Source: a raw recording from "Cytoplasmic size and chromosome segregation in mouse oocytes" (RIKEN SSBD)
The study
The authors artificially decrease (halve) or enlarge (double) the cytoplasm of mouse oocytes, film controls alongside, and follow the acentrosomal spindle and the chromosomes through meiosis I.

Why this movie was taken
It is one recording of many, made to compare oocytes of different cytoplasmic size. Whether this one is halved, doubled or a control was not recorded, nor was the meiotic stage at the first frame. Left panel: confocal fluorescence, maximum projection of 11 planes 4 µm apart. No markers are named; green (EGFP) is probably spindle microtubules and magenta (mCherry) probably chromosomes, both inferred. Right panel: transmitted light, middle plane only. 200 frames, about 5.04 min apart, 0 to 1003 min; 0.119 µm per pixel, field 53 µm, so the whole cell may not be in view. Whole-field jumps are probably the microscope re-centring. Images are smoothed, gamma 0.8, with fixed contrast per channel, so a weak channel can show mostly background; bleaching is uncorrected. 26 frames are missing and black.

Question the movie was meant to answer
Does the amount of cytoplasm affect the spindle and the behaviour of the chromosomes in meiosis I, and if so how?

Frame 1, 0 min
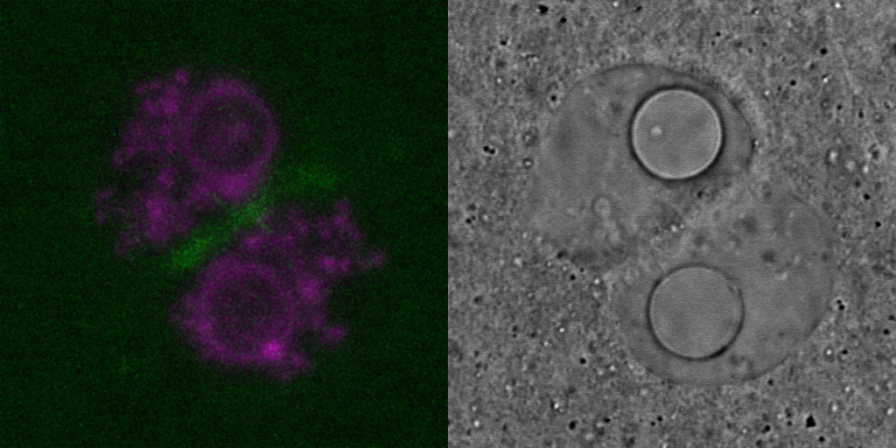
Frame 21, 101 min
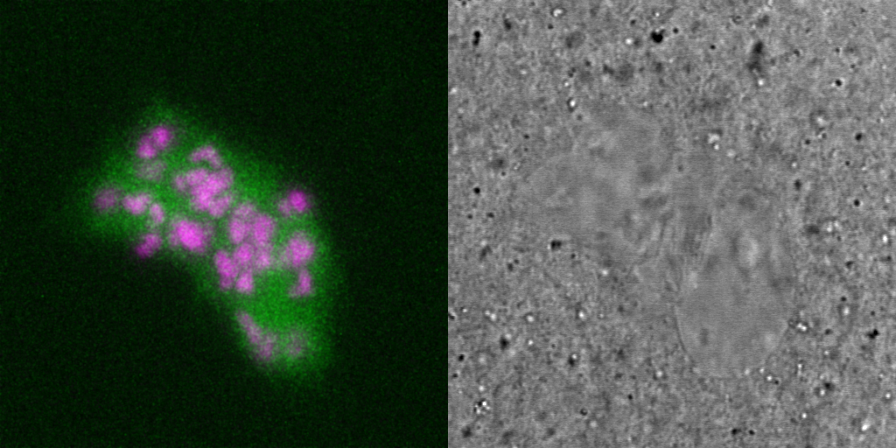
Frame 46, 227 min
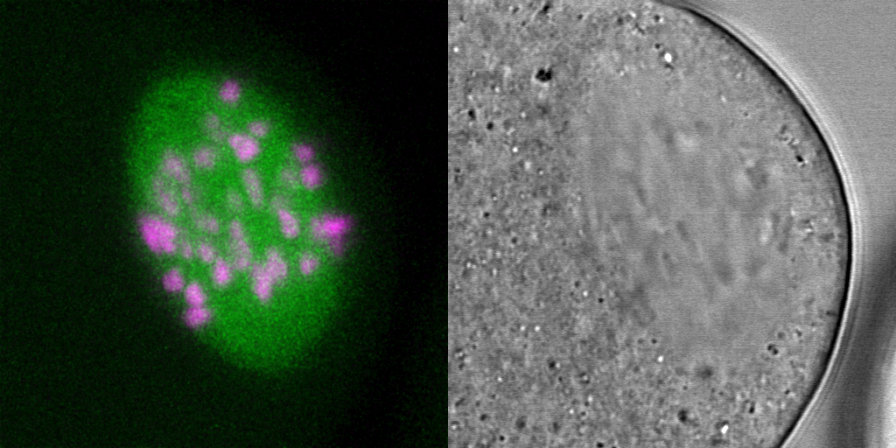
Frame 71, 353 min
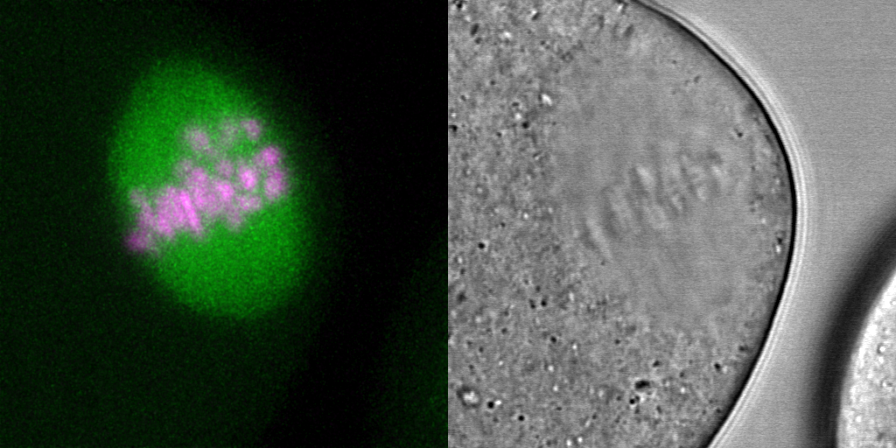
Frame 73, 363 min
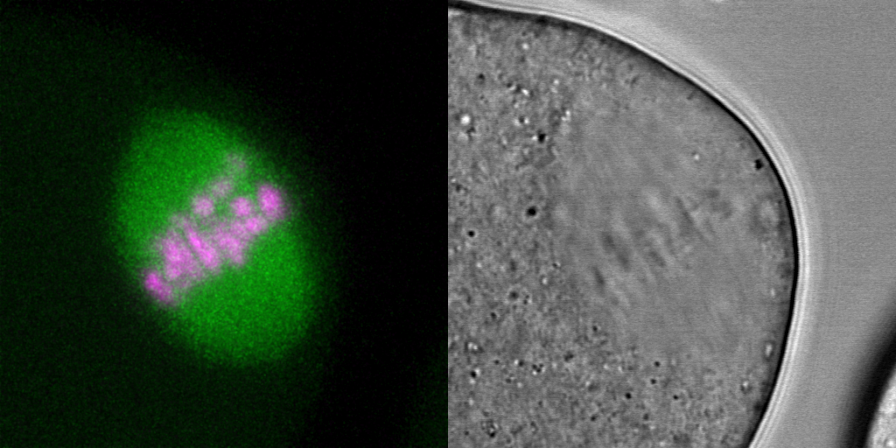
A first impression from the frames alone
Two nuclei merge their spindle assembly into one bipolar spindle. Seen: two intact germinal vesicles at 55 min, two chromatin clumps at 86 min, one bent continuous microtubule mass over both sets at 101-111 min, and one ovoid spindle at 227 min. Late in the movie about 35-40 bodies are counted, fitting two chromosome sets. Established: mouse oocyte spindles self-assemble from chromatin cues and many organizing centres, so pole number is not fixed by centrioles. Inference: the two assembly zones overlapped and were sorted onto one axis. The movie therefore varies chromosome number as well as, possibly, cytoplasmic volume, a confound the background does not mention.

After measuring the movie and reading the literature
Two egg nuclei end up sharing one spindle
In one filmed mouse egg cell (1 of 1 with two nuclei), two full-sized nuclei ended up sharing a single two-ended spindle that divided about twice the normal number of chromosomes in one division; how the sharing came about was not tested.

What was not tested comes first. This is one cell, and none of the three other movies has two nuclei. The donor sets carry no separate labels, only a projection is available, and no pole marker or inhibitor was used. So the outcome is seen, but the mechanism is not.

For the first hour this oocyte contains two complete nuclei pressed together, each with a nucleolus and a chromatin ring and with no membrane visible between them in the middle plane. Both break down between frames 13 and 15. The oocyte later has one spindle, one anaphase and one polar body. The same detector finds 37-48 bodies in prometaphase and 36-41 at the end, against medians of 18-22.5 in 3 of 3 single-nucleus movies, where 20 are expected. Maximum spindle area is 675 um2 against 240-399. Projection makes counts and sizes approximate, but it cannot create a second nucleus or a single division. Two chromosome sets on one functional spindle is therefore well supported in 1 of 1 two-nucleus cell.

How they came to share it is less certain. After breakdown the green mass has two lobes with a bridge over two chromatin clusters, and the first green focus lies between the sets. That favours overlap from the start. But at a stricter threshold frame 18 separates into two bodies, and the right lobe looks spindle-shaped, so two proto-spindles may have fused early. The straightening, from solidity 0.58 to 0.97, looks persuasive but is not specific: single-nucleus spindles are also irregular early. Projection could fill gaps or exaggerate bends.

One feature the first reader missed is a green plate in the cleft between the nuclei before breakdown. In frames 1-5 it is 19-27 um long and 3.6-4.9 times brighter than cytoplasm, with little red at that place, so it is not bleed-through. Single-nucleus movies show only specks. It may be microtubules shared by both nuclei. It nearly disappears in frames 10-12 and returns at frame 13, which weakens the idea that it seeds the shared spindle.

The suggested confound is half right: chromosome number does differ in this movie. Whether the authors intended it is unknown, because their paper could not be read. Cytoplasm doubling could not be measured.

The outcome is expected from known biology: mouse oocyte poles form by regrouping many organizing centres (PMC4501430), and the same laboratory fuses oocytes (PMC7253481). I found no open paper describing two germinal vesicles sharing one spindle. I rate it a new case of a known kind.

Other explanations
1. Two separate proto-spindles that fused within about 20 min. For: fusiform right lobe at frames 17-19, two objects at 50% in frame 18, green valley 0.54. Against: one connected object at 30-40% throughout; left lobe branched, not bipolar. About 25-30%; not excluded.

2. Two abutting or superimposed bipolar spindles persisting in projection. Against: one smooth outline, one midzone, one polar body. About 3%.

3. Two cells overlapping in z. Against: no membrane between nuclei in the middle plane, one anaphase. About 1%.

4. One split nucleus with only 20 bivalents. Against: two nucleoli, full-sized GVs, 36-48 bodies. About 3%.

5. Projection tilt. It could exaggerate the bending, fill a gap between lobes at different depths, and change lengths. It cannot create two GVs, the doubled bodies or the single division.

6. Ordinary early irregularity. Single-nucleus spindles are irregular too, so the change of shape alone does not show merging.

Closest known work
Nearest opened: PMC4501430 (passages). Mouse oocyte organizing centres are stretched along the nuclear envelope, fragment, then regroup and merge into two poles. Same: pole number set by merging, microtubules on the envelope before breakdown. Differs: one nucleus. Left as new: one cell in which two nuclei end in one spindle, with a green plate between the nuclei.

PMC7253481 (opened, passages): same laboratory, electrofusion of MI and MII oocytes with EGFP-Map4/H2B-mCherry. Differs: the passages describe a spindle around the MI chromosomes, not two GVs sharing one.

PMC11288632 (opened, passages): C. elegans meiotic spindle captures nearby sperm DNA. Same: distance-dependent joining of two genomes. Differs: preformed spindle, cell-cycle arrest.

PMC3220673 (opened, passages): halved mouse oocytes and the checkpoint; no fusion in the passages.

PMC12457643 (opened, passages): KIF11 and bipolarization, one nucleus.

PMC4728387 (abstract only): GV transfer and spindle size.

From memory only, untested: fusion of neighbouring spindles in Xenopus extract.

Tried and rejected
- Solidity as a measure of merging: 2 of 3 single-nucleus movies reach similarly low or nearly as low values early; no longer used as proof.
- Two-component fit as proof of two chromatin sets: also splits L10.
- Single connected object as proof of no separate start: fails at a 50% threshold in frame 18.
- Cell diameter by circle fit: arcs under 140 degrees, fits 55-76 um in the same cell, so cytoplasm doubling cannot be told.
- Otsu segmentation before breakdown gave whole-cell masks in other movies; ignored.
- Peak counts in frames 120-134 (46-59) are treated as inflated by dim, out-of-focus chromosomes; this is a judgement.
- Chromatin intensity across movies not compared, contrast is set per movie.
- No search returned two GVs with one spindle; weak evidence of absence.

